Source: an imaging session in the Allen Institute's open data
# Still stripes, restless cortex: a ring of activity in the visual cortex of a novice mouse

A mouse runs in front of a screen of motionless stripes. When the stripes are horizontal, its primary visual cortex settles into one pattern of activity and keeps it for as long as they stay, 45 seconds in the longest case. When they are vertical, the cortex does not settle. One set of neurons is active for a few seconds, hands over abruptly to another, and then to another. Together these patterns form a closed ring, and neurons at different depths move around it in step.

The likeliest explanation is that the mouse is moving its eyes. A sideways glance slides vertical stripes across the retina but leaves horizontal stripes almost unchanged. No eye record was available, so this remains an inference. What the session does show is that part of the apparently random activity in this cortex is one orderly, shared signal. It also shows that the neurons announcing a picture are largely different from those that hold it, and that a picture leaves its own negative behind for several seconds.

## The circuit and the experiment

Primary visual cortex receives the retinal image through the thalamus, mainly in layer 4, and passes it up to layers 2 and 3. Many of its neurons are known to prefer edges of one orientation. Some also care exactly where the light and dark bars fall, a property called spatial phase.

Here, 2,721 neurons were imaged for an hour in a head-fixed, 12-week-old female mouse. They lay in eight planes, each 400 µm square, from 40 to 320 µm deep. That spans layer 1 to roughly the top of layer 4. The calcium indicator jGCaMP8s was targeted to cell bodies and expressed across neuron types, so most cells are presumably excitatory, with unidentified inhibitory cells among them. Activity is given as percentage change in fluorescence (ΔF/F), sampled about 9.5 times a second.

The mouse was at the first stage of a change-detection task in which it must lick to earn water (Groblewski and colleagues, 2020). A static grating stayed on the screen for a median of 9 seconds. It was then replaced, with no gap, by one at right angles, 330 times in all; 27 of these changes brought free water. Each orientation came in two versions, half a turn apart. By the protocol's design these are photographic negatives of each other, with black and white exchanged. Which pair was vertical is assumed from the usual convention for this display.

Each change produced a burst that peaked within 0.2 seconds, and the population identified the standing orientation essentially without error. The mouse ran for 96% of the hour, at a median of 32 cm/s, so this is a portrait of cortex during locomotion.

## 1. Vertical stripes put the population on a ring

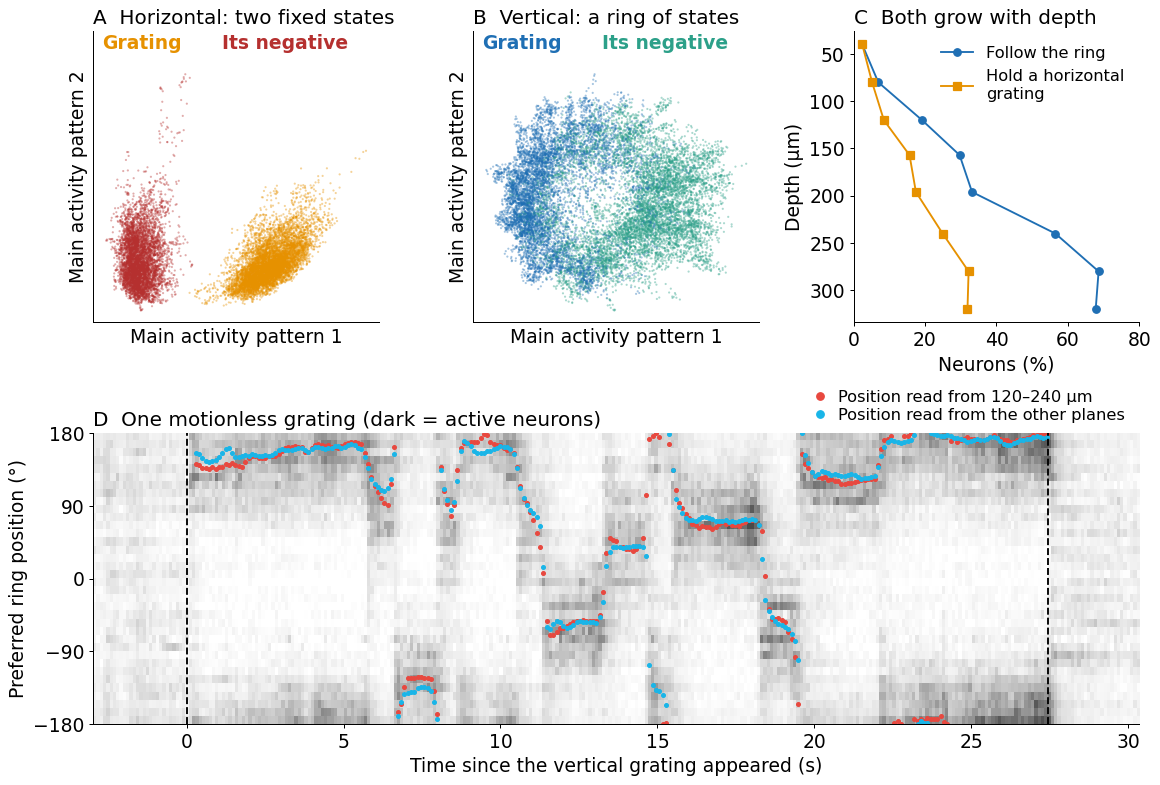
Neurons cared greatly about which bars were black. Well after the onset burst, 61% responded differently to the horizontal grating and its negative, against about 0.1% by chance. The two pictures produced two separate states of the population (panel A, where each dot is one moment). A single imaging frame told them apart 99.9% of the time.

For the vertical pair, that figure fell to about 84%. The cause was a continuous family of states arranged around a hollow centre (panel B). The two vertical gratings favoured opposite sides of the ring, 177° apart on average. Under either one, however, activity wandered widely, with a spread of about 65°.

Of all neurons, 1,164 (43%) followed the ring, meaning that position on it predicted over a tenth of the variance in their half-second activity in held-out trials. A typical one was active over about 135° of the circle, and preferred positions covered the whole circle. For these cells, ring position read from other planes explained a median 21% of the variance. The picture actually on the screen explained 6%, and it added almost nothing once ring position was known. Two separate sets of imaging planes agreed on the position to a median of 6°, against more than 60° when their timing was mismatched (panel D).

Glow from surrounding tissue does not explain the ring. About as many cells followed it whether that glow was left in or fully subtracted, and neighbouring cells preferred nearly unrelated positions. Running speed was only weakly related to the wandering (correlation 0.2). Brain movement should disturb the recording under any picture, yet large steps came 18 times a minute in the vertical patterns and only about once in five minutes in the horizontal ones.

A ring is what phase-sensitive neurons should produce when a repeating pattern slides across them, because a shift of one full stripe cycle restores the original image. Other work supplies the missing piece: in head-fixed mice, 96.6% of rapid eye movements, or saccades, are roughly horizontal (King and colleagues, 2023). On this reading, ring position is the position of the stripes on the retina.

One test gave little support. If the eyes tended to stay put, the offset around the ring should carry over from one vertical grating to the next. It did so weakly when the grating returned as its negative (correlation 0.26) and not at all when it returned unchanged. Frequent eye movements could erase such a link, but a wandering state generated inside the brain is not formally excluded.

## 2. The lasting picture belongs mainly to deeper neurons

The share of neurons following the ring rose from 7% at 80 µm to 33% at about 200 µm and 68% at 280 to 320 µm (panel C above). The share strongly active several seconds into a horizontal grating rose from 5% to 32% over the same range. Deep cells did not simply have cleaner signals; their frame-to-frame noise was larger. Strong onset responses to any grating also grew commoner with depth, but less steeply, from 19% of cells to 53%. The average onset response was nonetheless large at 80 µm, 5.6% ΔF/F against 3.3% at 320 µm, because a few cells there responded very strongly.

Few neurons ignored the screen altogether. Only 122 (4.5%) showed no onset response, no preference among the gratings and no ring tuning. They made up 29% of the 41 cells in layer 1, 17% at 80 µm and under 1% in the two deepest planes. They were not a hidden reward population: 16% changed their activity around drinking, against 25% of other cells. Weak responses were common, though, and a third of all neurons were not strongly driven by anything shown.

Visual responsiveness is known to increase from layer 2 to layer 4 in mice (O'Herron and colleagues, 2020). A plausible mechanism here is that cells near the thalamic input inherit a continuing report of local light and dark. Most superficial cells may need richer pictures than these four.

## 3. The cortex bursts at jumps, but the mouse does not answer them

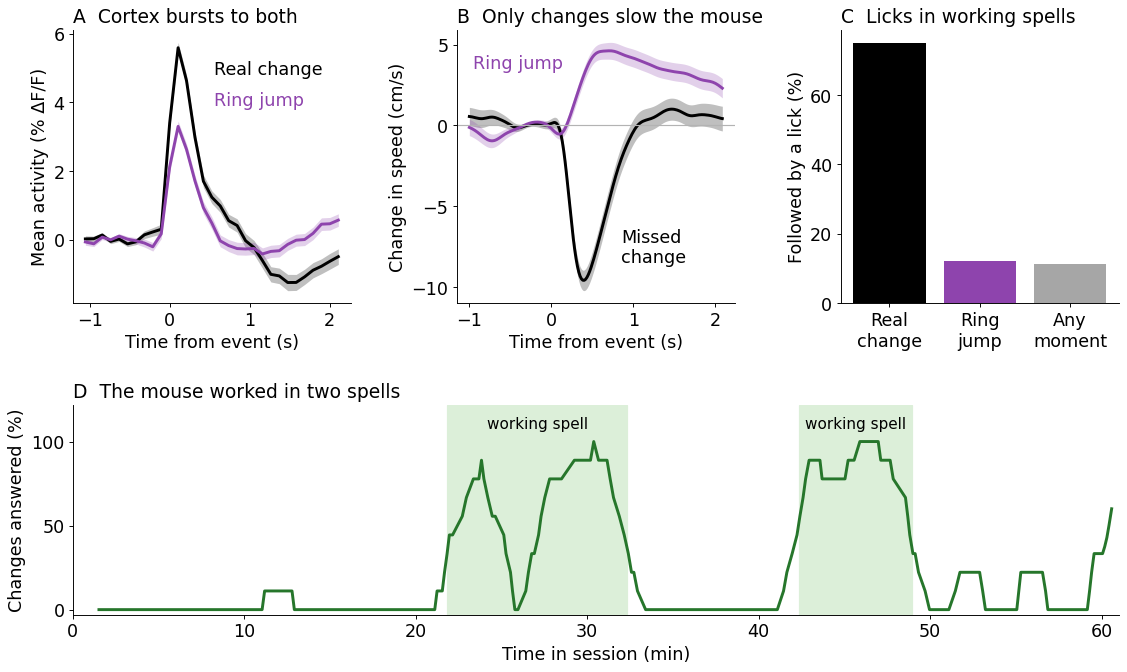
Movement around the ring came in steps. The population made 400 jumps of more than 45°, about 17 per minute of vertical stripes. The median jump was 76° and was mostly complete in 0.2 seconds. When one set of planes jumped, the other moved the same way 95% of the time. Jumps were most frequent when the mouse was slow, at 27 a minute below 20 cm/s and 6 a minute above 40 cm/s.

Most jumps came with a population burst, averaging about 60% of the response to a real change (panel A; shading is standard error). A quarter of these bursts exceeded the median response to a real change.

The mouse treated the two events quite differently. In the spells when it was working, it licked after 75% of real changes. It licked after only 7 of 58 jumps (12%), matching the 11% expected at any comparable moment (panel C). Real changes made it slow down, whereas jumps were followed by a gain of 3.5 cm/s (panel B), against 1.0 cm/s at other moments of matched speed. Even this novice was therefore not simply licking whenever its visual cortex became more active.

Besides the smaller size of the burst, two mechanisms could keep it from being fooled. The population went on signalling "vertical" through every jump, so a downstream circuit that reads orientation would see nothing happen. Saccades are also known to bring a non-visual signal to this area from the pulvinar, a thalamic nucleus, which makes self-made image motion look different from real motion (Miura and Scanziani, 2022). The session cannot choose between these. Part of the burst may indeed be non-visual: spontaneous bursts also occurred under horizontal stripes, at 16 to 22 a minute against 30 to 33 under vertical ones.

## 4. Missed changes reach both the cortex and the legs

By its licks, the mouse was a poor performer, answering 62 of 303 scored changes. The hits were bunched (panel D above). It answered just 1 of 116 changes in the first 22 minutes. It then answered 54 of 72 in two working spells totalling 17 minutes, and almost stopped between them.

Its running showed that it noticed far more. On 218 misses with no licking nearby, it slowed by an average of 8.6 cm/s from a starting speed of 34. The slowing began within about 0.2 seconds, was deepest at 0.4 seconds and was over by one second. Sham changes, in which the picture stayed the same, had no such effect. The slowing was already 7 cm/s during the unproductive first 22 minutes.

The cortex responded similarly whatever the outcome. Its onset burst was 5.2% ΔF/F on hits and 4.7% on misses, not a reliable difference. Allowing for slow drift over the hour, neither the pattern of that burst nor the activity before it predicted a hit better than chance. What limited this mouse was probably the link from seeing to licking, or its willingness to use that link, in circuits beyond those recorded. The slowing could be an innate reaction to a sudden visual event or an early learned expectation of water.

## 5. One set of neurons announces a picture and another holds it

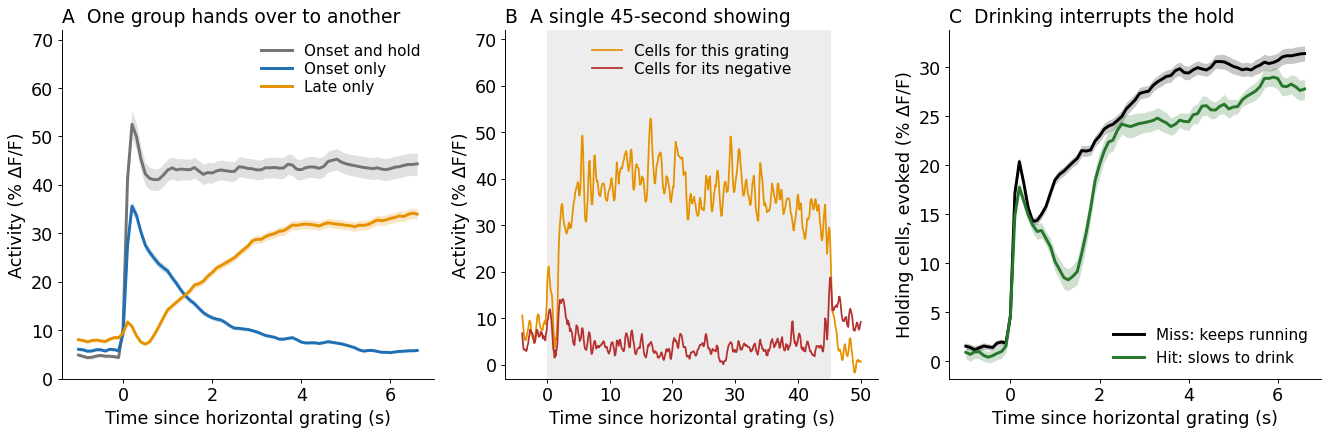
Horizontal stripes, which gave a steady response, reveal how the circuit treats an unchanging picture. At onset, 627 neurons (23%) responded strongly, by more than 10% ΔF/F. At 4 to 6.5 seconds, 556 (20%) were strongly active. Only 206 did both for the same grating. That overlap is more than chance, but most members of each group were absent from the other.

The 421 onset-only cells peaked at 0.2 seconds and had lost half their response by 1.2 seconds. The 350 late-only cells barely moved at first, reached half strength at 1.8 seconds and levelled off at about 4 (panel A, showing held-out trials without licks). The pattern distinguishing a grating from its negative was highly repeatable both early and late, with correlations of 0.93 and 0.96 between separate trials. Yet the early pattern correlated with the late one at only 0.28. The onset also reports what has just vanished: about 45% of onset-only responses depended on where the ring had stood a moment earlier.

The slow rise is hard to blame on a sluggish indicator, because the same cells lost half their signal within 0.3 seconds of the grating's removal. Once established, their activity hardly faded. Holding cells were at least as active after 10 to 15 seconds as after 5, and they kept most of that level through single showings of 45 seconds (panel B) and over 30 seconds. Only about one in ten held for both a grating and its negative.

Average activity hides all of this. It returns to its previous level within about a second of a change, as if the cortex had lost interest, while the identity of the active cells keeps changing.

With drifting gratings, some neurons in this area are known to weaken over seconds while others strengthen. The balance depends on inhibition from parvalbumin and somatostatin interneurons (Heintz and colleagues, 2022). The same mechanism is a reasonable guess here, with the onset burst recruiting inhibition that delays the late cells. Tiny movements of the eye may also help keep their input fresh.

## 6. Drinking interrupts the held picture

Between 1 and 1.8 seconds after a hit, the holding cells' response was half its size on misses, 10% against 20% ΔF/F, although the same stripes were on the screen (panel C above). It had largely recovered a second later. Free water caused a similar drop. Across the whole population, 18% of neurons were less active after rewards than after misses, and about 5% were more active.

Running is the obvious suspect, since locomotion is known to raise the gain of visual cortex. The mouse travelled at 10 cm/s while drinking and at 35 cm/s after a miss. On 36 near-stops without licking or water, the population changed somewhat as it did after rewards (correlation 0.55 across cells).

Yet speed does not explain the interruption. At 5 to 15 cm/s, the held response was 53% of its usual size during drinking but 109% when the mouse slowed without licking. Away from licks it weakened only in rare moments near standstill, by about 40 to 50%. Dry licks on the run also left it intact. Something else about drinking is probably responsible, perhaps a brief shift in arousal or a narrowing of the eyelids. The same cells dimmed slightly even when their grating was absent, so brain movement may contribute.

## 7. A vanished picture leaves its negative behind

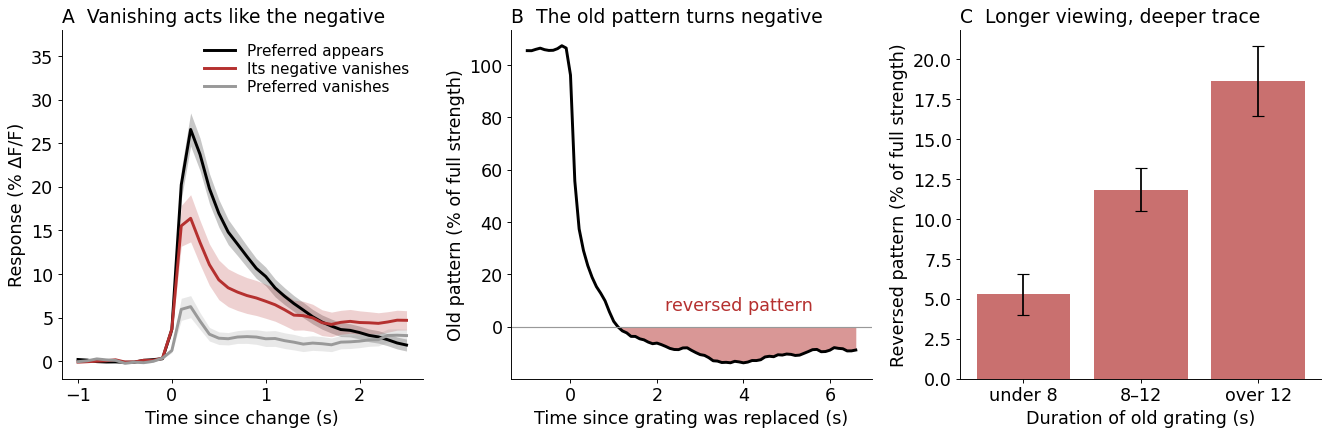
The response to a change depended on what had just disappeared. A group of 133 neurons responded briefly to one horizontal grating, by 23% ΔF/F over the first half second, and hardly at all to its negative. These cells also fired when that negative vanished, by 14%, but gave only 5% when their preferred grating vanished (panel A). The same vertical gratings took over the screen in both cases. This is expected of cells that sense local brightening and darkening, since removing a black bar brightens the same place as adding a white one.

A slower trace followed. After a horizontal grating was replaced, its population pattern fell to zero in 1.1 seconds and then reversed (panel B). At 3 to 4 seconds the cortex carried the pattern of the old grating's negative at 13% of full strength, on top of its response to the new picture. In showings that lasted long enough, 9% remained at 7 to 10 seconds. At 5 to 6.5 seconds, the population still revealed which horizontal grating had gone before on at least 84% of trials, where chance is 50%.

The trace grew with exposure. It was 5% after gratings shown for under 8 seconds, 12% after 8 to 12 seconds and 19% after longer ones (panel C). The same progression appeared on missed trials outside the working spells. Leftover calcium cannot explain it, since that would preserve the old pattern instead of reversing it. Allowing for running, reward and time in the session left it unchanged.

The ring left a negative too. After vertical stripes ended, a faint pattern remained 176° from the last position occupied, even among trials with the same picture on the screen. The circuit had adapted to its own recent state, whether or not the eyes had set that state.

These are the properties of a negative afterimage, although nothing here shows that the mouse perceived one. Adaptation in the retina or thalamus could produce it, as could fatigue of the cortical cells that had been holding the picture.

## What this cortex is doing

In this one mouse, on one day early in training, upper visual cortex carried three things together: a brief announcement of change, a lasting and position-specific description of the stripes, and a faint negative of the previous picture. None of the onset measures reliably separated the changes the mouse answered from those it let pass. A single session cannot say which of these features training has shaped. The eye-movement explanation does make a firm prediction: with the eye tracked, each jump around the ring should coincide with a sideways saccade, and its size should match the fraction of a stripe cycle that the eye crossed.

